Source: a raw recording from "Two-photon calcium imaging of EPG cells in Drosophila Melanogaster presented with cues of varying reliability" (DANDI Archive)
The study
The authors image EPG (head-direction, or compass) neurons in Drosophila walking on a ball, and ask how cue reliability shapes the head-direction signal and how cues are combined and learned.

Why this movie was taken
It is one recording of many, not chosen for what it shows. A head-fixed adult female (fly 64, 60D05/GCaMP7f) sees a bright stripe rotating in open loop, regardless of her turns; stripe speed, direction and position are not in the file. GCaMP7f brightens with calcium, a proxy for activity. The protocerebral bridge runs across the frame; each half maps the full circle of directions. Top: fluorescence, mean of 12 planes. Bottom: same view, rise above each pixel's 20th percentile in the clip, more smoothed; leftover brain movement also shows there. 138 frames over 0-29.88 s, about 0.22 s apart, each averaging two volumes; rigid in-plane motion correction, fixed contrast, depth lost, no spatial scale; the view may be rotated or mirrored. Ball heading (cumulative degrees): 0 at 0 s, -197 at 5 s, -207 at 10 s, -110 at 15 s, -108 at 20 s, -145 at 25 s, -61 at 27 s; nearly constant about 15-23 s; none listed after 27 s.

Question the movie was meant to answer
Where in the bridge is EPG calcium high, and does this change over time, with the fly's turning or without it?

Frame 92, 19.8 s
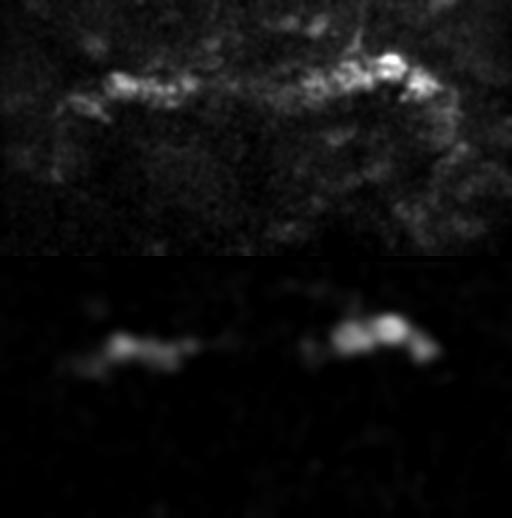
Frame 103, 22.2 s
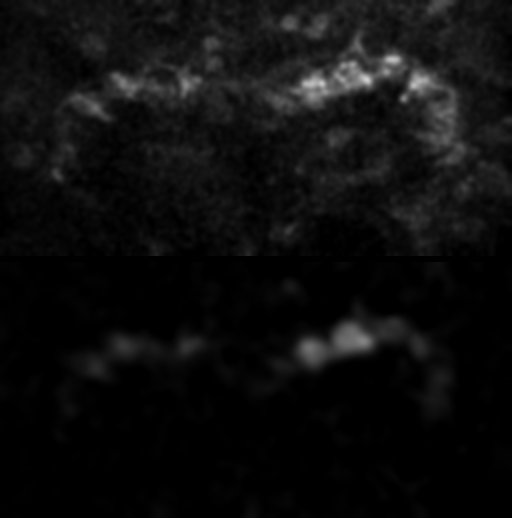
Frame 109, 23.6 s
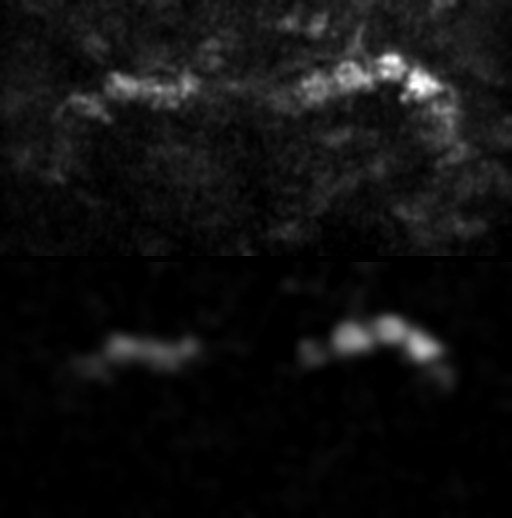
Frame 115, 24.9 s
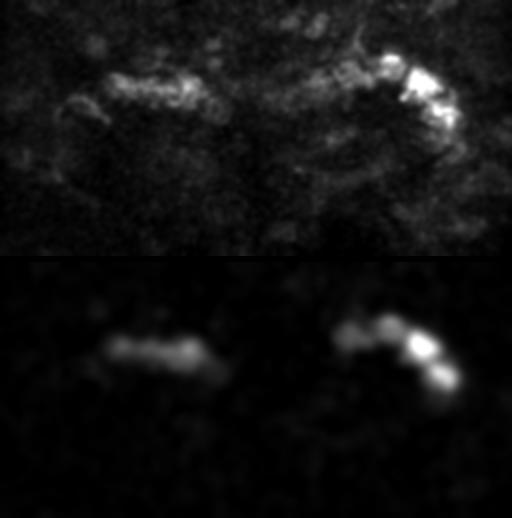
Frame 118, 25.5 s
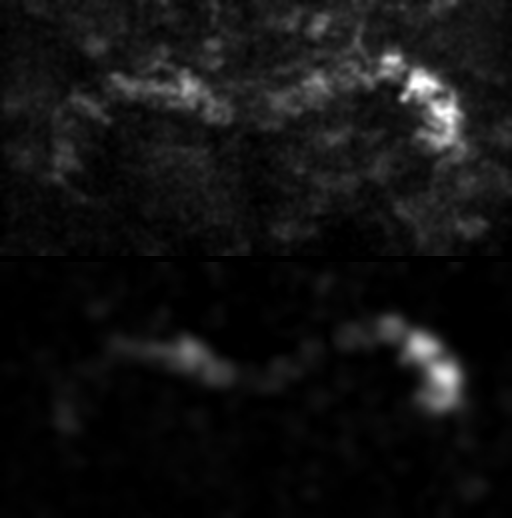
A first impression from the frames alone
Bump fades, broadens and slides back in a still fly, then re-forms ahead with no obvious lasting lag. From about 20.9 to 22.9 s the peak in the brighter half moves back more than one glomerulus while dimming and spreading. From 23.1 s it re-forms at the third glomerulus, and by 24.9 s the pattern matches that about 17.9 s earlier. The bump thus recovers the position a steady circuit would predict instead of resuming from the slipped one. At the matching phase of the first circuit (about 3-5 s), with the ball turning, the bump was strong and did not slide back. Heading is constant until 23 s and changes by -21 deg in 23-24 s, so recovery roughly coincides with renewed turning. One possibility is that visual drive keeps a hidden position while attractor gain falls in quiescence and returns with movement. The fly was also nearly still at 15-20 s while the bump advanced, so stillness alone is not sufficient.

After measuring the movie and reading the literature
Resting fly's compass signal weakens, slips, catches up
Once, in one of six recorded flies, the brain's compass signal faded to about half, spread out and slipped back about 50 degrees for two seconds while the fly was not turning, then strengthened and caught up with where it had been one circuit earlier; why is untested.

Compass (EPG) neurons hold heading as a bump of activity that appears once in each half of the protocerebral bridge. I asked whether the bump really fades, spreads and slips back at 20.9-22.9 s, and what returns it.

What cannot be tested comes first: the stripe's position, forward walking and depth are not in the file, and there is one such event, in 1 of 6 movies. The cause is therefore inference.

The event itself is real. With each half decoded on its own, the bump reaches 550 deg at 20.3 s, slips to about 490 at 22.7 s and returns to 598 by 24.9 s. Amplitude falls to about half or less, and the slip survives all 15 baseline choices. In the brighter half the fifth glomerulus falls from 442 to 118 while the third rises from 83 to 198; the earlier 16-18 s profile fits the slipped one better than a faded pre-slip profile, in both halves. In the weaker half the trailing rise is small. Averaging planes or slight tissue movement could distort brightness, and a small change at 22.7 s exists, but the halves agree in compass direction, which a symmetric tilt would not give. A roll is not excluded.

A shorter slip at 19.2 s came at 0.8 of median amplitude, the bump already trailed by 20-56 deg at 17.5-19.5 s, and the first circuit was uneven. Recovery therefore meets the earlier circuit's register, not a known stripe position.

The leading account is falling gain late in a stop, followed by resetting by the visible stripe. Fly 63 supports part of it: its bump is weak in 6 of 8 quiet seconds, stays stripe-paced and brightens with walking. Other results oppose it. In this fly only 2 of 11 quiet seconds are dim, and 14-20 s were near normal. Fly 63 has 37 dim frames and no slip among them. Amplitude follows turning speed in only 4 of 6 movies. Rest is not sufficient for dimming; low gain is not sufficient for slipping. A stripe reversal, or a weakly driving stripe position combined with rest, remains open. A hidden stored position is not needed.

The nearest paper opened, PMC9729112, already ties bump amplitude to rotational speed through dopamine; PMC5440168 found width unaffected. The source paper calls the bump stable in a fly that is not moving. What is left as new is one observed slip and rapid catch-up during a fade.

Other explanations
1. Stripe reversal, jump or blank at 21-23 s (15%): no trace, so not excluded. Against: described as rotating; the first circuit at the matching lag shows nothing like it.
2. Stripe in a weakly driving sector, with or without rest (15%). For: bump speed is uneven in both circuits, and rest alone did not dim it at 14-20 s. Against: at the matching phase of the first circuit the bump was strong, but the fly was then turning, so the two are confounded.
3. Ongoing attractor jitter unrelated to gain (10%). For: the 21-deg slip at 19.2 s at 0.8 of median amplitude. Against: rapid return to the previous circuit's register.
4. Axial movement, or the averaging of 12 planes (8%). For: background minimum at 22.2 s and correlation step 0.934 to 0.955 at 22.7 s. Against: halves shift to the same compass direction, anatomically opposite in mediolateral terms (phase-step correlation 0.86); trailing glomeruli rise while leading ones fall. A roll is not excluded.
5. Indicator decay or simple fade and flatten (5%). Against: right gl.3 rises 83 to 198; fade-plus-flat fits poorly on the right (R2 0.08) though moderately on the left (0.58).

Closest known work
Nearest: PMC9729112 (opened in part): EPG bump amplitude correlates with rotational speed, largely through ExR2 dopamine neurons. Same: weaker bump with little turning. Left as new: a slip of position and catch-up under a rotating stripe in one resting fly (in passages read).
PMC5440168 (opened in part): E-PG amplitude, but not half-width, varies with angular velocity. Same: amplitude. Different: here the bump also broadens.
PMC12724720 (preprint, opened in part): EPG activity increases with rotational speed. Same: amplitude. Different: no slip in passages read.
PMC12321575 (source, opened in part): weaker cues give wider bumps and poorer accuracy. Same: width and accuracy go together. Different: between cue conditions, not moment to moment.
PMC10060160 (mouse thalamus, opened in part): network gain varies with cue conflict and predicts realignment and drift. Same: gain linked to registration. Different: mouse, cue shifts and darkness.
PMC4704792 and PMC6320684 could not be opened, so older fly papers on bump fading are unchecked.

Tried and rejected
Rejected as explanations: uniform dimming or bleaching; saturation; in-plane drift; symmetric axial tilt; baseline choice (percentiles 2-30, three scalings); turning as the driver at 15-23 s; simple fade and flatten on the right. Inconclusive: phase lag at rest in fly 63 (sign depends on assumed period); tissue-structure change at 22.5-22.7 s, among the ten largest but only 0.107 against a median of 0.088. Went against the gain-at-rest account: quiet seconds with normal or high amplitude, low-amplitude frames without slips, a slip at near-normal amplitude; amplitude-speed correlation not positive in 2 of 6 movies.

